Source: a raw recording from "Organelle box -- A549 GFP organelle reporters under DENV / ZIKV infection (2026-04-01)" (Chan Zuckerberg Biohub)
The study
Live A549 human lung adenocarcinoma cells, each well carrying one GFP-tagged organelle marker (SEC61B, TOMM20, EEA1 or CLTA), were imaged in 3D every 6 h on a spinning-disk confocal, uninfected or after Dengue or Zika virus was added, two wells per condition.

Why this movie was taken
It is one of 17 Zika fields with the EEA1 marker (wells C5, C6), collected alongside Dengue and uninfected fields for comparison; it was not chosen for what it shows. This field is from well C6. Left: GFP-tagged EEA1, marking early endosomes, as a maximum projection that may not span the cells' whole depth (gamma 0.7; brightest parts can saturate). Right: label-free phase, one plane. Four frames at 0, 6, 12 and 18 h after the first; filming began a few hours after virus was added, exact delay and dose not given. 0.352 µm per pixel, each panel about 210 µm wide. No channel shows which cells are infected. Cells can move, divide or detach unseen between frames. Contrast is fixed; bleaching, drift and focus are uncorrected. Fields of one well may overlap and are not independent replicates.

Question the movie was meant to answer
Do the early-endosome signal and the cells' number, shape and appearance change over 18 h in a Zika-exposed well, and does any change differ from uninfected or Dengue-exposed wells?

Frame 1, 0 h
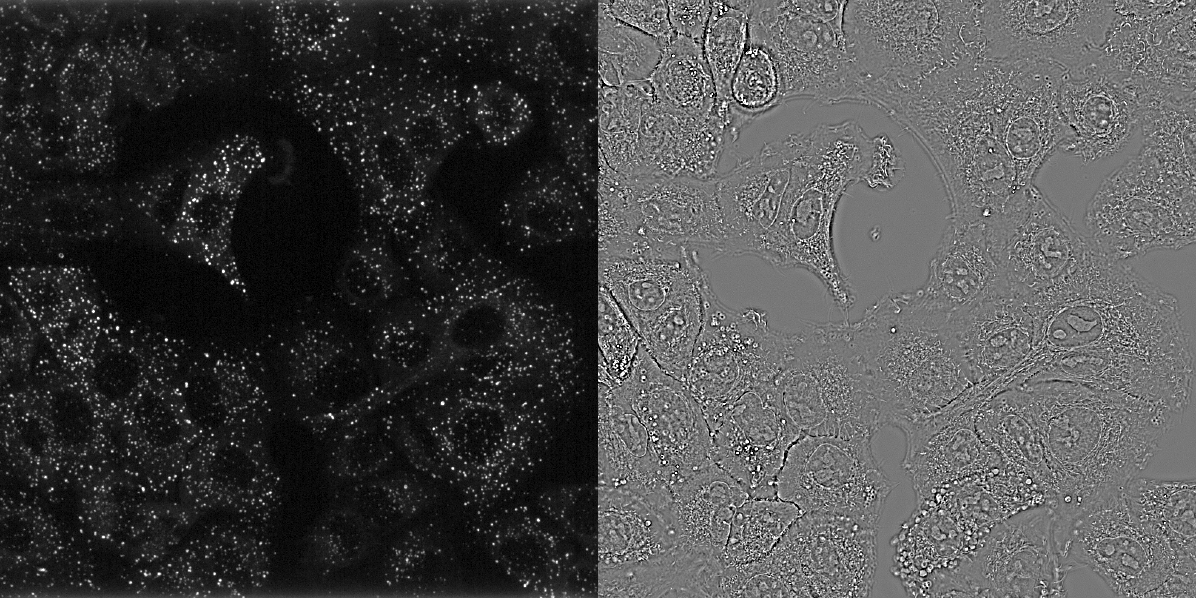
These A549 epithelial cells continually take up membrane and cargo, and the early endosome is their first sorting station. There, EEA1 binds Rab5 and the lipid PI3P and tethers incoming vesicles so that they fuse; cargo is then recycled to the surface or sent on toward lysosomes. In other work, Zika virus enters by clathrin-mediated endocytosis, meets EEA1 within minutes and fuses from late endosomes at about 10–15 min (Vero cells, PMC6500006), then replicates on ER membranes. With filming starting hours after virus addition, much of the first entry wave has probably passed, so the movie mainly probes whether the endosomes and cells change as any infection proceeds.

At this point the endosome system looks intact. EEA1 sits on many small, separate puncta spread through the cytoplasm, over a weak haze that is probably unbound cytosolic protein. Nuclei stand out because they exclude the haze; the puncta projected over them probably lie above or below. Puncta brightness differs between neighbours, probably from unequal reporter expression, though endosome load or cell height could contribute.

Most cells are flat and attached, with clear nuclei and nucleoli, in a patchy monolayer. A spindle-tailed, EEA1-rich cell borders a large cell-free gap. One cell is rounded and compact, and a cell or pair with two nuclei is packed with refractile granules or vacuoles; either could reflect stress, but neither identifies infection.

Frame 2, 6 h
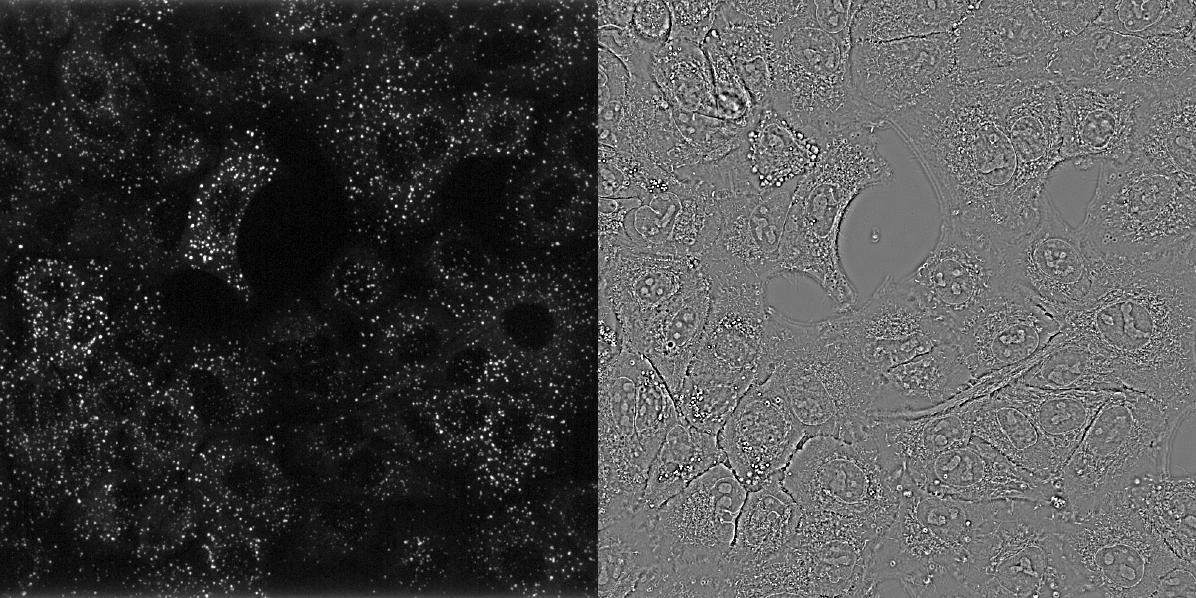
The cells are closing the monolayer's gaps by spreading and by dividing, while their early-endosome network keeps its organisation. Neighbours now occupy much of the space around the spindle-tailed cell, leaving a small pocket beside its tail and a main gap narrowed from about 1,500 to 1,200 µm²; the smaller gaps elsewhere have also shrunk or closed. In at least two places a single nucleus has given way to two adjacent nuclei with a fresh, straight boundary between them, which is best explained by division since the last frame, although six-hour sampling hides the steps. The tailed cell's smooth, concave edge suggests a membrane under tension between adhesions.

EEA1 still marks small, separate puncta, with no widespread swelling or perinuclear collapse. In the tailed cell, bright puncta have become denser near the base of the tail, probably through transport along microtubules as the cell reshapes.

The compact cell and the granule-packed cell or pair are no longer recognisable where they were. A granular, blebby-edged cell now lies beside the tailed cell, but whether it is either of them is unclear; it keeps a clear nucleus and EEA1 puncta, so it is not evidently dead. Most cells remain flat, so there is no widespread cytopathic effect; that does not exclude infection.

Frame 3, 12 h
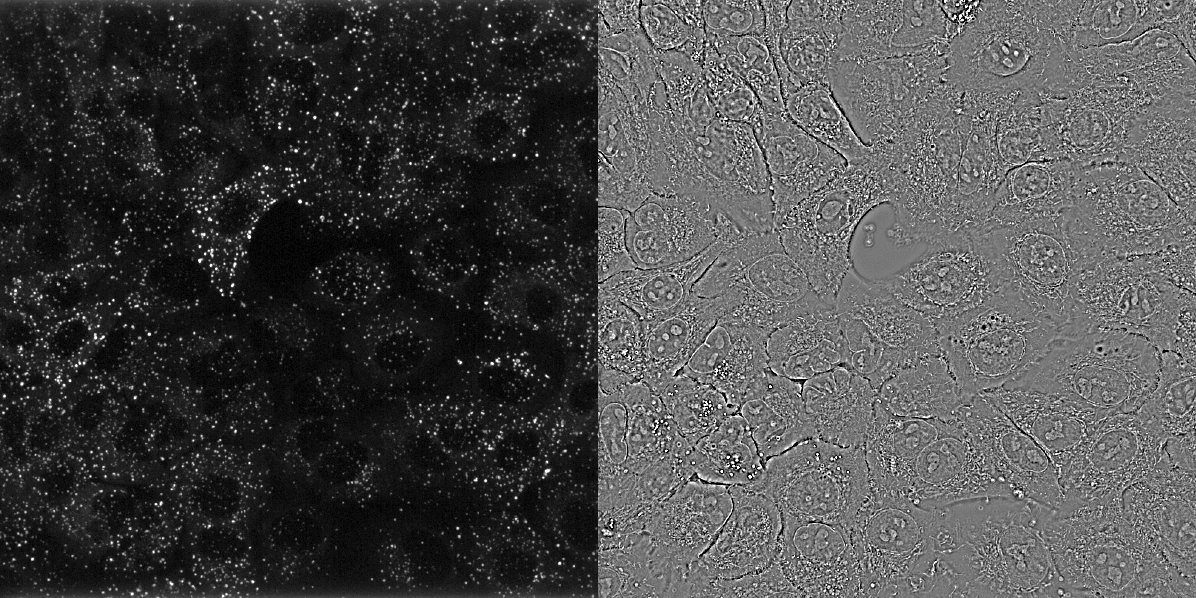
The cells have nearly sealed the monolayer, and their early endosomes keep a dispersed, punctate organisation. The pocket beside the spindle-tailed cell and the separate gap among the cells across from it have closed, and the main gap is down to about 320 µm², roughly a quarter of its area six hours earlier. Part of its border now appears to be a thin, smooth sheet with few EEA1 puncta, probably a lamella advancing ahead of the organelle-rich cell body. A puncta-rich cell with a large, clear nucleus stands at this border.

The tailed cell has become a broader wedge among its neighbours. Its endosomes are still concentrated on the tail side of the nucleus, only slightly less tightly than before, with some puncta now lining the concave free edge. The grouping has therefore outlasted much of the shape change; transport along microtubules and local differences in uptake could both maintain it.

Elsewhere EEA1 puncta remain small and separate. The granular, blebby cell is no longer recognisable; it may have detached, recovered or moved. One cell shows several dark vacuole-like spots near its single large nucleus, without obviously swollen EEA1 endosomes. Continued spreading argues against widespread cytopathic damage so far, but not against infection.

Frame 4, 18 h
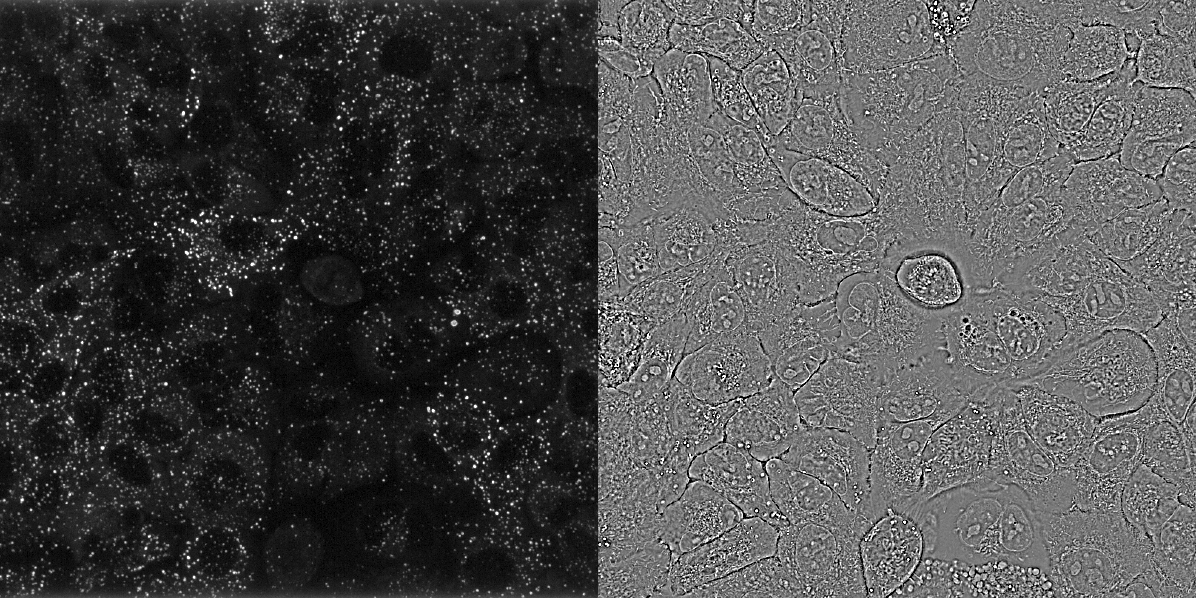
The monolayer is now sealed and more crowded, and a few individual cells have changed while the early-endosome network as a whole holds. About 70 nuclei are recognisable, against roughly 45 at the start, so division has probably added cells, although some may have moved in. The formerly tailed cell lies broad among its neighbours, with its EEA1 puncta still concentrated beside the nucleus.

Two compact, sharply outlined cells stand where flat cells stood six hours ago, one over the former gap and one near the lower edge, so they have probably rounded up in place. The first apparently was the puncta-rich cell at the gap border, with about 50 EEA1 puncta then and fewer than 10 now over a haze, which makes low reporter expression an unlikely explanation. A dark band crosses its haze and no nuclear envelope is visible, so a metaphase plate excluding cytosolic protein is a good possibility. EEA1 may have left membranes, or some endosomes may lie above the imaged depth. The second cell shows no clear band and could be mitotic, stressed or detaching.

The vacuolated cell now shows two adjacent nuclei with dark vacuoles beside both, so it has probably divided, or completed mitosis without separating. Toward its thin margin, two EEA1-ringed compartments about 2 µm across have appeared, probably swollen early endosomes or macropinosomes. Each encloses a small phase-dark spot, whereas the larger perinuclear vacuoles lack a comparable EEA1 rim.

These changes are local, with no widespread cytopathic effect by 18 h. Attributing any of them to Zika needs infection staining.

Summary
Early endosomes sort what A549 cells take up. EEA1 helps them capture and fuse with incoming vesicles, and in other work Zika passes through this compartment within minutes on its way to late endosomes (PMC6500006). At 0 h, EEA1 marked many small, separate puncta in mostly flat, attached cells around open gaps. By 6 h the cells had narrowed those gaps, single nuclei had become pairs with new boundaries between them, and the spindle-tailed cell had gathered bright puncta near its tail base. By 12 h the main gap was about a quarter of its 6 h area, and the tailed cell had broadened with its endosomes still grouped beside the nucleus. By 18 h the monolayer was sealed and more crowded. Spreading and migration probably drove closure together with division. Two cells had then rounded up and carried mostly EEA1 haze, one with a dark band that suggests metaphase; the vacuolated cell had two nuclei, and two EEA1-ringed compartments lay toward its margin. Elsewhere puncta stayed dispersed, without widespread swelling, perinuclear collapse or cell loss.

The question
The movie answers this partly. The endosome pattern is stable: puncta density changes only from about 6.8 to 7.6 per 100 µm² of cell area. Cell shape and packing do change: cell-free area falls from about 10% to none, and recognisable nuclei rise from roughly 45 to 70, though some cells may have moved in. Similar behaviour occurs without virus. In two uninfected fields, cell-free area fell from 42 to 9% and from 36 to 17%, puncta density was likewise nearly steady (6.4 to 6.9 and 6.9 to 7.4), and metaphase and granule-packed cells were present; one Dengue field also closed its gaps (30 to 11%). So gap closure, rounding and granules are not specific signs of Zika. The one possible difference is bright EEA1 compartments about 2 µm or larger: a few appeared in this and two other Zika fields, but none was detected in the two uninfected or one Dengue field. That is too few cells and fields to conclude anything, and infected cells are unmarked. Small brightness changes cannot be judged without correction for bleaching and focus. Absence of widespread damage by 18 h is also weak evidence, since A549 apoptosis has been reported 48 h after high-dose Zika infection (PMC7349056).

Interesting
1. Two EEA1-ringed compartments, about 2 µm across, appear at 18 h toward the margin of a cell whose dark vacuoles were already visible at 12 h. Each encloses a small phase-dark spot, while the larger perinuclear vacuoles lack such a rim, so they could be macropinosomes or swollen early endosomes at a different stage from those vacuoles, or unrelated to them. I am fairly sure of the rings, not their cause. Minute-scale imaging with fluorescent dextran, then Zika envelope staining, would test this.

2. The compact cell over the former gap apparently was a flat, puncta-rich cell at 12 h, and it lost most visible EEA1 puncta as it rounded. In other work Rab5 vesicles persist in mitosis and cluster around spindle poles (PMC6163544), so EEA1 may have left membranes, or the projection may miss endosomes in a raised cell. I am moderately sure that it is mitotic, from the dark band in its haze. A DNA dye, a full-depth stack and PI3P and Rab5 probes would separate these.

3. Near the lower edge at 18 h, a broad, thin area surrounds two adjacent nuclei, with puncta mainly near them, and the vacuolated cell also has two nuclei where it had one at 12 h. Either could be a binucleate cell, from failed cytokinesis or fusion, or two recent daughters. I am unsure. A membrane label with frequent imaging would decide, and comparing frequencies across wells would test a link to Zika.

